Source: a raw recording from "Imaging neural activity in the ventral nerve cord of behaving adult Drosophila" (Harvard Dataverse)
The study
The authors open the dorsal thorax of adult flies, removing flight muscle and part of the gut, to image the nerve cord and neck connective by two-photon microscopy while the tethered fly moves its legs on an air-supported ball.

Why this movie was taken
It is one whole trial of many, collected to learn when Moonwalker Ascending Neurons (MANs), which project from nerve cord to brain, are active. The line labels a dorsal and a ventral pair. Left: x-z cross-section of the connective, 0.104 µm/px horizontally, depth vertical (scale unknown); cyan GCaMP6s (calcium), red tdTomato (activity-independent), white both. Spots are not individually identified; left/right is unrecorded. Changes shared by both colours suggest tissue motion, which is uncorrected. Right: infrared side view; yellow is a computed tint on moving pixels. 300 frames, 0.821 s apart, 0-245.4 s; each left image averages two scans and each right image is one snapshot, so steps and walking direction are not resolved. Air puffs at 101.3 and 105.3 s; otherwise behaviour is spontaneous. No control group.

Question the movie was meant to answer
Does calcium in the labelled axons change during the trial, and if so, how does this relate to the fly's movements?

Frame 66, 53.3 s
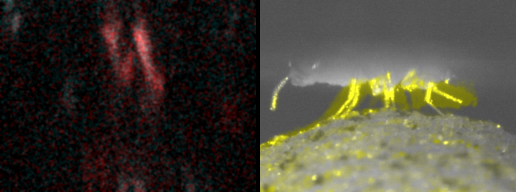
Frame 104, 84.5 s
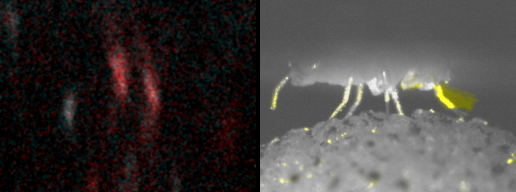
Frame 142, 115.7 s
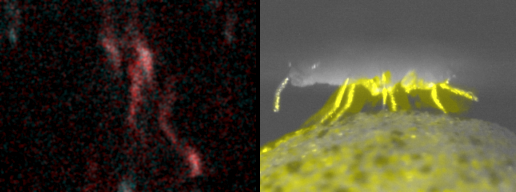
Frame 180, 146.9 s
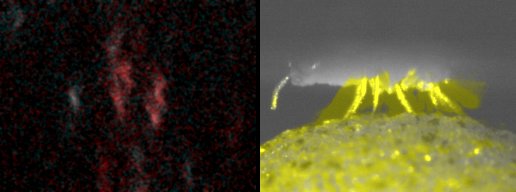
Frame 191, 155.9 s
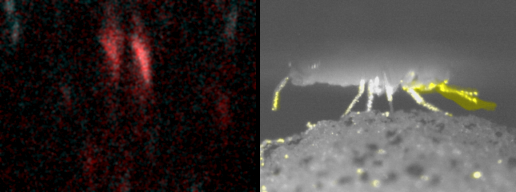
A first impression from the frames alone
A body-end posture change begins with most large MAN bursts and is held through the long one. Seen: the process swings toward the ball near the rises at 23.0, 56.6, 71.4-73.9 and 116.5 s, and stays displaced through much of the 25 s event (clear at 119.0 and 133.0 s) relative to stands such as 20.5 or 202.7 s. Earlier notes found this alignment better than chance, with similar placement at rises in two other trials of this fly. Inference: MAN firing may track a tonic whole-body posture (abdomen bend, bracing, pushing, or proboscis or antenna movement) rather than steps. Its identity is unknown, and swings at 101.8, 155.1 and 191.2 s bring no burst, so it is not sufficient.

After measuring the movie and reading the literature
Fly's rear body shifts when MAN neurons fire
In four recordings from two tethered flies, 39 of 50 bursts in a set of nerve-cord-to-brain neurons came with a small forward shift of the rear of the body (about 14 expected by chance), but whether the fly moves its abdomen actively or is merely shoved by its own leg pushing was not tested.

What could not be run comes first: no movie here measures force on the ball, muscle activity or order at full frame rate, and no control line was listed. Active and passive movement of the rear body therefore stay unseparated.

Moonwalker Ascending Neurons run from the fly's nerve cord to its brain. The source paper links the dorsal pair to moments when the fly straightens all six legs and pushes down on the ball. The first reader saw something else: a thin process, hanging from the body end opposite the grooming legs, that swings when these neurons fire.

The swing is there. In the main movie the tip jumps from 10.0 to 20.5 px at 23.0 s and from 16.0 to 23.4 px at 116.6 s, and stays displaced through the long event (median 18.7 px, against 10.9 px in quiet stands). Its position follows the decay-corrected calcium ratio at 0.53, more than any circular shift gives, and at 0.46 after ball and leg motion are removed. One rule applied to all four movies gives swings at 39 of 50 rises, with about 13.7 expected, weakest in 16:06 with 8 of 15. It is not sufficient: 29 of 71 swings bring no rise.

The process is probably on the abdomen, an inference from body layout. Whether it is living tissue or debris matters little, because fly 4 lacks it and shows the strongest link: its bare rear wall moves forward with calcium (r=0.65) while the stage patch does not (-0.13). The shift is under half a pixel. In fly 1 the bare wall is weaker (0.23-0.49), so there the object carries most of the signal. The sample is two flies.

Processing does not explain it. Two-scan averaging and single snapshots blur timing, and saturation flattens bursts, but trial-swapped traces, a lateral spot and stage patches show no such link.

Cause is untested. The likeliest reading is that pushing carries an abdominal component. Abdomen position predicts calcium better than lagged leg and ball images in three of four movies, by little in two; in the main movie the legs win (0.38 vs 0.30). With the ball still, the link ranges from 0.61 down to 0.21. Leg thrust shoving a glued abdomen remains a serious rival. The tonic-posture idea is only partly supported: posture follows inferred activity and is held in the long event, but many swings are silent.

Nearest in print are the source paper and a later screen that estimated abdomen pose and found MAN coding of pushing and backward walking. I found no abdomen result for MANs in passages read or searches; supplements were not seen.

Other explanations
1) Passive: leg thrust or internal pressure shifts a glued abdomen while MANs follow leg pushing alone. For: published correlate; head patches also move weakly (dx r 0.19-0.36, boxes contaminated by leg tint); leg and ball images with one-frame lags predict calcium BETTER than abdomen in the main movie (0.38 vs 0.30), contrary to the simpler model in a check, and predict part of abdomen motion (R2 0.16-0.22). Against: abdomen predicts better than, or about as well as, lagged legs in the other three movies (16:06 0.16 vs at most 0.14; 16:15 0.24 vs 0.20; fly 4 0.54 vs 0.36); thorax patch has no consistent dx link. Snapshots measure thrust poorly. Probability 0.3.
2) MANs tied to an abdominal act separate from pushing. For: partial r given leg images 0.34-0.63. Against: 29/71 swings lack a rise; the main-movie lag model; weak non-moving correlation in 16:15 (0.21). Probability 0.15.
3) Debris shaken by legs, tether or puffs: the object may be inert, and puff-time swings may be passive, but fly 4 shows the link without it and 16:06 has no puffs. Probability 0.03.
4) Imaging artefact from tissue motion: axon position uncorrelated in fly 1 (|r| up to 0.09 with decay-corrected ratio), result unchanged when regressed out, lateral spot flat. Fly 4 axon depth has a small link (-0.17), and removing it leaves PC1 at 0.71. Probability 0.02.
5) Proboscis or antenna: wrong end, if the orientation is right.

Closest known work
NEAREST, opened: PMC6197219 (source): same line, and its described dMAN events are six-leg push-downs. Left as new: the accompanying rear-body displacement, counted in 4 trials of 2 flies.
PMC10076225 (opened, passages): ascending-neuron screen; pose of six legs and abdomen estimated, ball pushing classified, MANs encode pushing and backward walking. In the passages read, no MAN-abdomen result is given; per-line supplementary data not seen.
PMC9411199 (opened, passages): long-term nerve-cord imaging; nothing on MANs and abdomen found.
Abstract only: PMC5702315 (ventral abdominal muscles, no MANs), PMC4425497 (ovipositor extension, no MANs), PMC12222017 (connectome; MAN inputs not checked).

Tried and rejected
My first draft said leg and ball images predict calcium less well than the abdomen in all four movies. With one-frame lags and a random forest that fails in the main movie (0.38 vs 0.30), so I narrowed it to 3 of 4. A random forest on abdomen alone does worse than ridge (0.21, 0.06, 0.07, 0.51), and adding abdomen to lagged legs gains 0.03 in the main movie, 0.15 in 16:06 and 0.24 in fly 4, but costs 0.02 in 16:15. In 16:06 and 16:15 all these R2 values are small. Mean ventral-edge height did not track calcium consistently (r=-0.19, -0.01); that script also crashed on missing data and was fixed in a check. Fly 4 rises were first cut by percentile (14/17), now by the common rule (9/9). Debris-only and tissue-motion explanations set aside as under rivals. Head boxes hold 25-37% leg tint and cannot settle head motion.

